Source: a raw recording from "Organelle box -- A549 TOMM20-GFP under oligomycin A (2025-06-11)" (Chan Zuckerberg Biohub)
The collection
Live human A549 lung adenocarcinoma cells, GFP-tagged at the endogenous TOMM20 (mitochondrial outer membrane), were given oligomycin A (0.5 or 5 µM), which blocks mitochondrial ATP synthase, or DMSO vehicle. Filming began about 3 h or 21 h after treatment, with nine fields in one well per condition; fields of one well may overlap and are not independent replicates.

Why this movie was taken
It is one field of well 05, uninfected cells given 0.5 µM oligomycin A 3 h before the first frame. It was not chosen for what it shows and may be uneventful. Top left: TOMM20-GFP, a maximum projection that may not span the cells' whole depth. Top right: brightfield, one plane. Bottom left: nuclear stain. Bottom right: merge, GFP green and nuclei magenta. Spinning-disk confocal, 0.349 µm per pixel. Only three frames, at 3, 4 and 5 h after treatment, so cells can move, divide or detach unseen between them. Fluorescence is reduced in size and shown at gamma 0.7 with fixed contrast; the brightest parts can saturate. Bleaching, drift and focus are uncorrected.

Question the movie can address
What do the mitochondrial marker, the nuclei and the cells look like from 3 to 5 h after this dose, and does anything change between frames?

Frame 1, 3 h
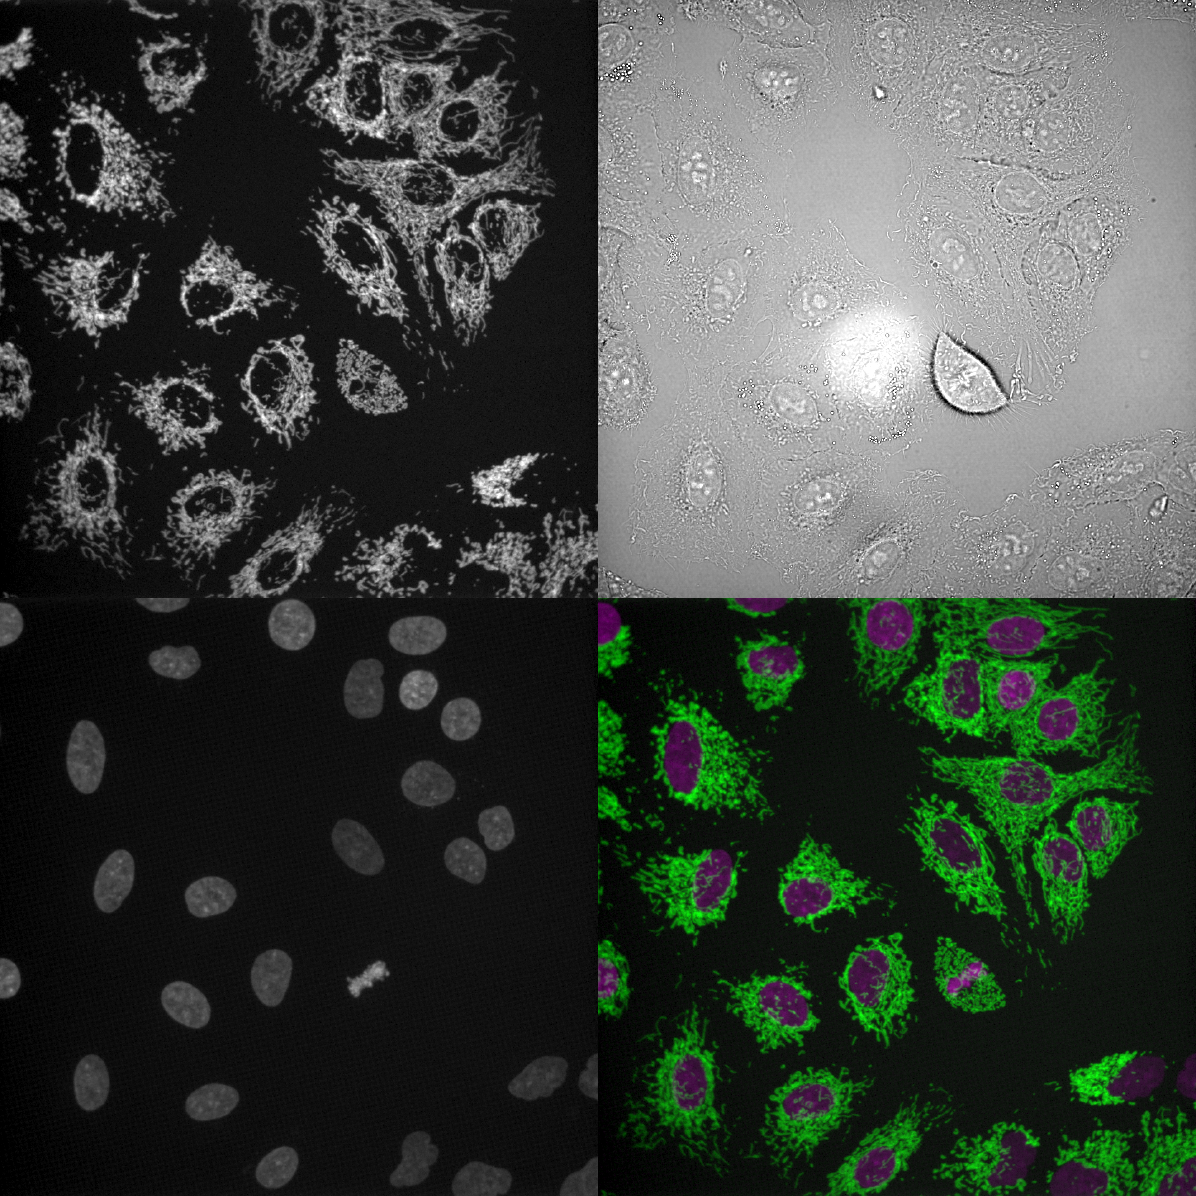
These A549 cells carry GFP on TOMM20, a receptor that admits nuclear-encoded proteins through the mitochondrial outer membrane, so the marker reports where mitochondria are and what shape they take, not their ATP output or membrane potential. Normally, respiration pumps protons across the inner membrane and ATP synthase uses their return to make ATP, while fusion and fission keep reshaping the network. Oligomycin blocks the synthase's proton channel. In other cells this slows respiration, pushes ATP production toward glycolysis and can promote fragmentation (PMC7914502); the movie asks whether shape, nuclei or survival change from 3 to 5 h.

At 3 h most cells are attached, spread and in interphase, with intact, mostly oval nuclei and visible nucleoli, so there is no widespread death. Their mitochondria surround the nucleus and differ between neighbours: the crowded group holds long tubules reaching into the cell extensions, while several more isolated cells have shorter rods and dots. A vehicle field at 3 h holds a similar mixture, equally little broken up, so this variation needs no drug; a field given ten times the dose is already finely fragmented. One cell is in mitosis, its chromosomes condensed into a somewhat ragged, metaphase-like plate, its body retracted and its mitochondria short and scattered, as mitotic fission probably explains. At least this cell reached mitosis despite the treatment.

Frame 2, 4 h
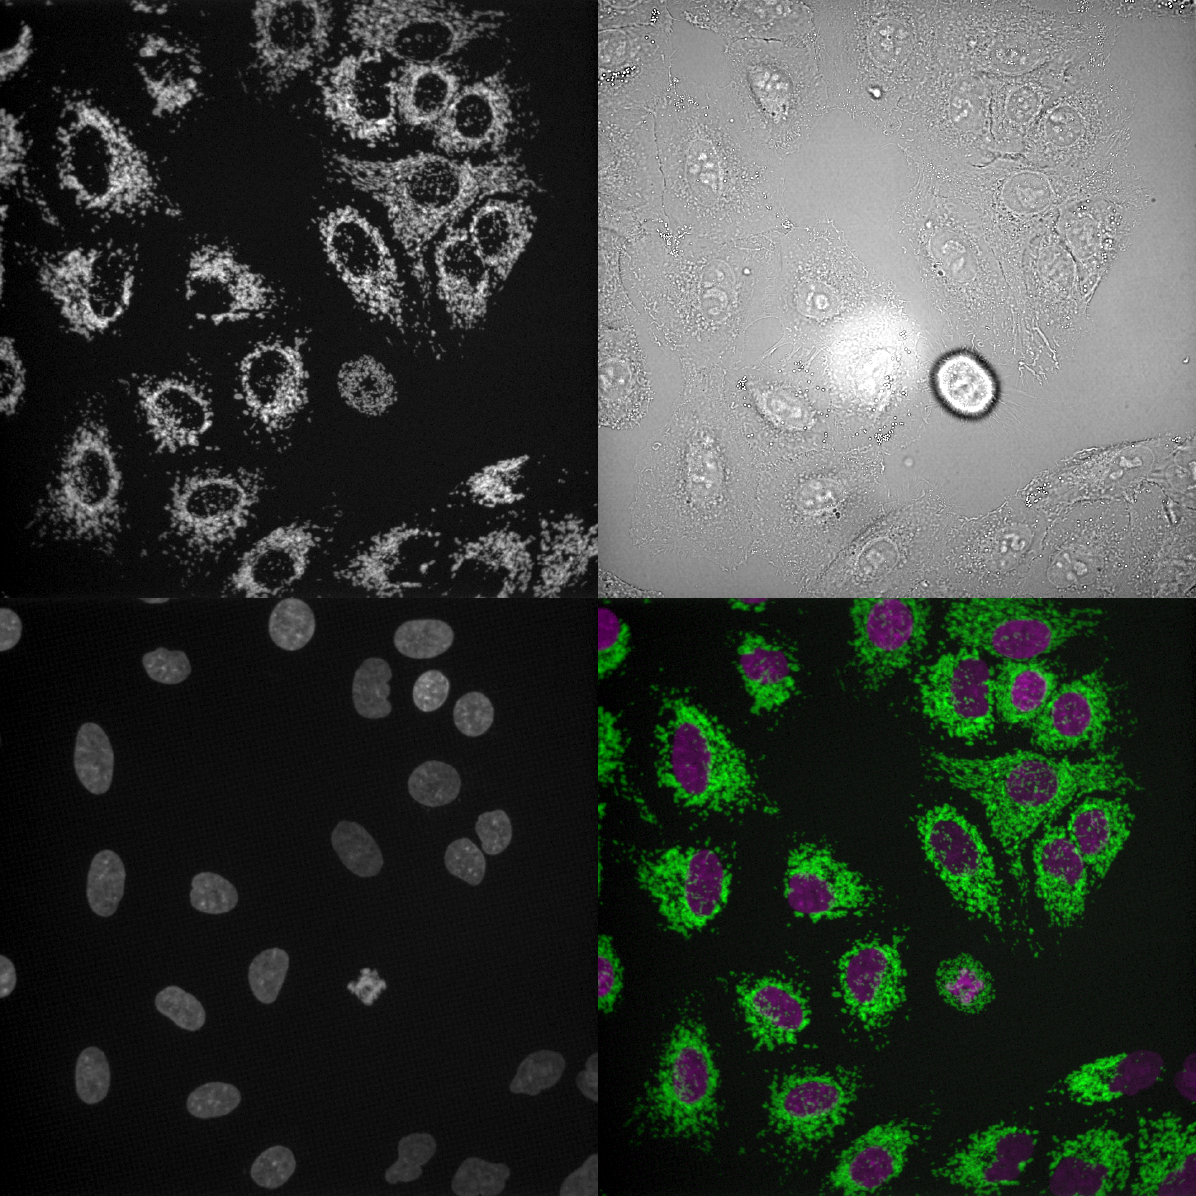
Between 3 and 4 h mitochondria fragment in almost every interphase cell. The crowded cells that held long tubules now contain mostly short rods and dots, and the filaments reaching into their extensions have become scattered pieces; free ends per length of mitochondrion rise by about a third. Fine detail is as crisp as before, so defocus is an unlikely explanation. Fission has outpaced fusion. In neuroblastoma cells oligomycin fragments mitochondria and promotes cleavage of the fusion protein OPA1, a job of the protease OMA1 (PMC7914502), and in bioenergetic stress AMPK acts on MFF, a receptor for the fission protein DRP1 (PMC11451547); neither is visible here. A vehicle field filmed on the same schedule keeps many filaments and gains only about a tenth more ends, so filming alone probably does not explain the change, though light could add to the drug.

The cells tolerate this so far: they stay attached, with intact nuclei and visible nucleoli. The mitotic cell has rounded up fully, but its chromosomes are still condensed in one mass, now a lobed ring with a dimmer centre. That is what a plate looks like down the spindle axis, so the spindle has probably turned, though looser alignment is possible. An hour without visible separation hints at a delay, perhaps from low ATP, but one cell cannot show that.

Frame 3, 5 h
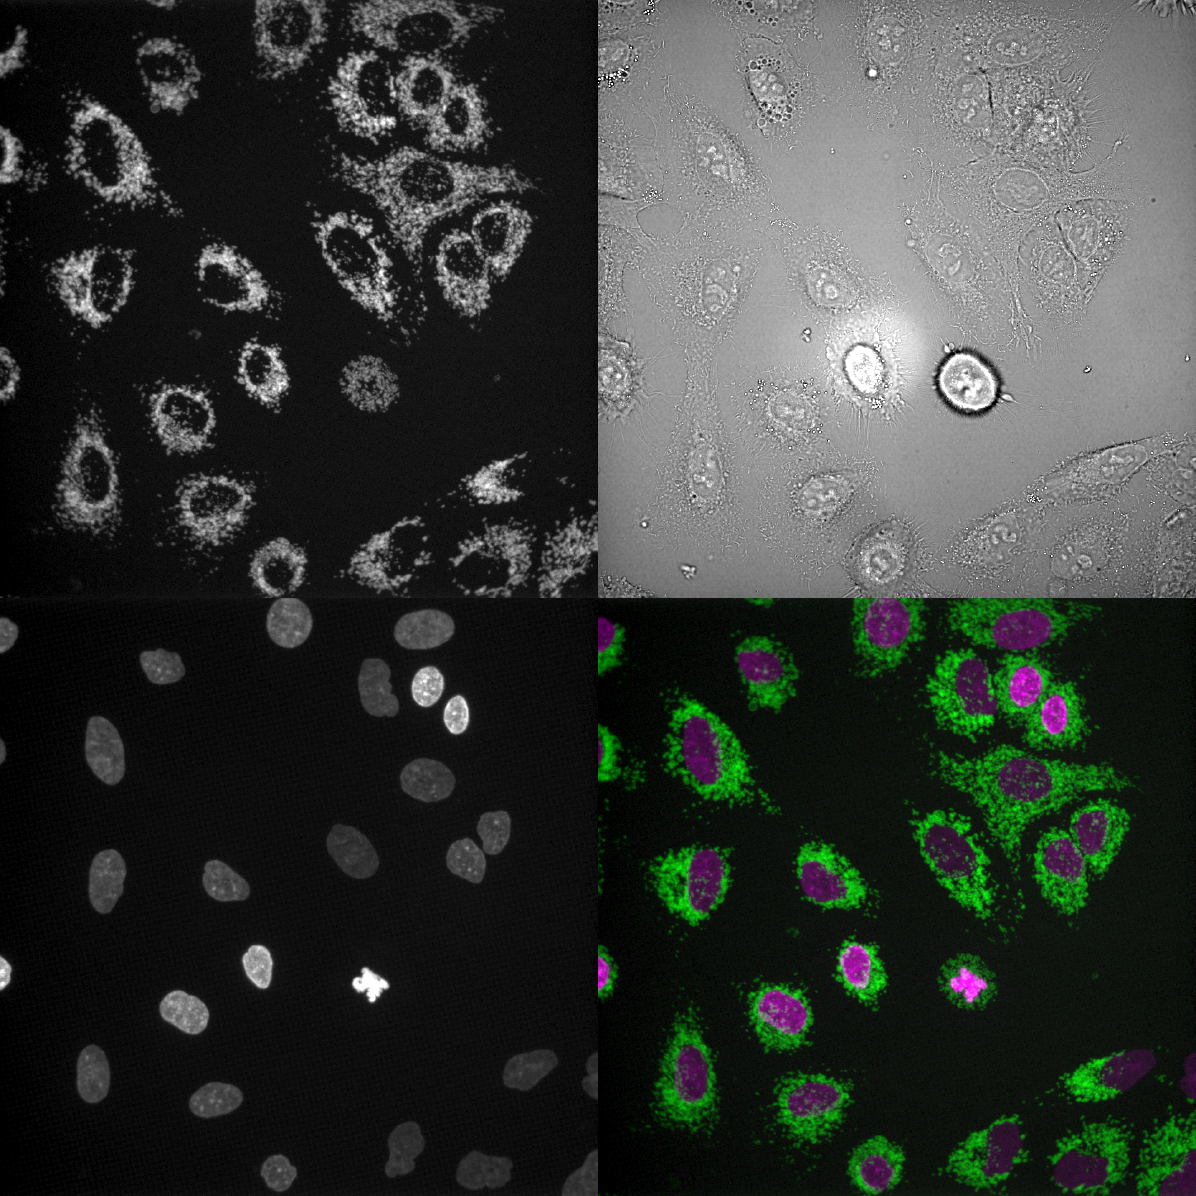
Between 4 and 5 h the stress reaches whole cells, but only some of them. Several isolated cells and one at the margin of the crowded group draw in, leaving spiky retraction fibres, and their mitochondria gather tightly around the nucleus. Another cell, which had only a few vacuoles before, fills with them, as does its neighbour, while its mitochondria look hazier and rounder. Most others stay spread, with mitochondria as fragmented as at 4 h and no sign of tubules recovering.

Five interphase nuclei take on about two to three times more stain while neighbours stay dim, so a general imaging change cannot explain it. Two of them lose about a quarter of their area, suggesting chromatin compaction, but their total stain also rises and two others brighten without shrinking. Extra dye therefore probably enters or is retained, through a leakier membrane or weaker ATP-driven efflux. Conversely, the nucleus of a contracted cell shrinks just as much and stays dim. In a vehicle field by 5 h one nucleus also brightens more than twofold as its cell draws in, so oligomycin is not required. None has broken into apoptotic fragments, and death is not established.

The mitotic cell, still rounded, holds its chromosomes in one brighter, lobed clump, partly saturated, so its inner arrangement is hidden. Still no separation after two hours strengthens the case for mitotic delay; ATP shortage, light or dye toxicity could contribute.

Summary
TOMM20-GFP marks the mitochondrial outer membrane and so reports mitochondrial shape and position, not ATP. Mitochondria balance fusion against fission. Oligomycin blocks ATP synthase, and other work links such stress to fission through OPA1 cleavage (PMC7914502) or AMPK acting on the DRP1 receptor MFF (PMC11451547); neither is visible here.

At 3 h the cells are spread with intact nuclei. Crowded cells hold long tubules, several isolated cells have shorter mitochondria, and one cell is in mitosis. By 4 h mitochondria in almost every interphase cell are short rods and dots, while the cells remain attached. The mitotic cell has rounded up, its chromosomes in a ring, without visible separation.

By 5 h fragmentation persists and stress reaches some whole cells: several contract, drawing mitochondria close to the nucleus, and two neighbours fill with vacuoles. Five interphase nuclei gain two to three times more stain, and two of these shrink; a third nucleus shrinks but stays dim. The mitotic chromosomes remain in one clump. Most cells stay spread, and no apoptotic nuclear fragments appear.

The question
The movie answers the descriptive question clearly for these three times: the cells change. Mitochondria go from mixed tubules and rods at 3 h to widespread fragments at 4 h, and do not recover by 5 h. Nuclei stay similar from 3 to 4 h, then a subset brightens and three shrink at 5 h. Some cells contract or vacuolate between 4 and 5 h, and one stays in mitosis in all three frames.

It answers only partly what causes this. A vehicle field on the same schedule fragments much less, and a field at ten times the dose is fragmented already at 3 h, which points to oligomycin for the mitochondria. But nuclear brightening and some contraction also occur with vehicle, so light, dye or handling contributes to those. These are single fields from single wells, and neither ATP nor death is measured.

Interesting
First, tubules survived about 3 h in drug, then fragmented within the first filmed hour. Free mitochondrial ends rose by about a third here and by a quarter to two-fifths in two other fields of this well, against about a tenth in vehicle. Slow energy decline could explain this, or imaging could tip over cells the drug has sensitised; imaging alone looks insufficient. The timing is clear, the cause uncertain. Compare treated wells kept dark until 5 h.

Second, nuclear brightening, nuclear shrinkage and cell contraction do not always coincide: three cells, one in the crowded group, brighten and contract, while a contracted cell near the lower edge has a shrunken but dim nucleus and the vacuolated cell stays dim too. Dye entry or retention, chromatin compaction and cell shape may therefore change separately. I am fairly sure of the mismatch, less so of its meaning. Add an impermeant death dye, an efflux inhibitor and a histone reporter.

Third, the mitotic cell shows no separation for two hours. This could mean spindle-checkpoint arrest from low ATP, or light or dye damage; strong blue light alone prolongs mitosis in RPE1 cells (PMC10620154). The delay is likely, but rests on one cell. Track many mitoses at short intervals with spindle markers, with and without drug and dye.

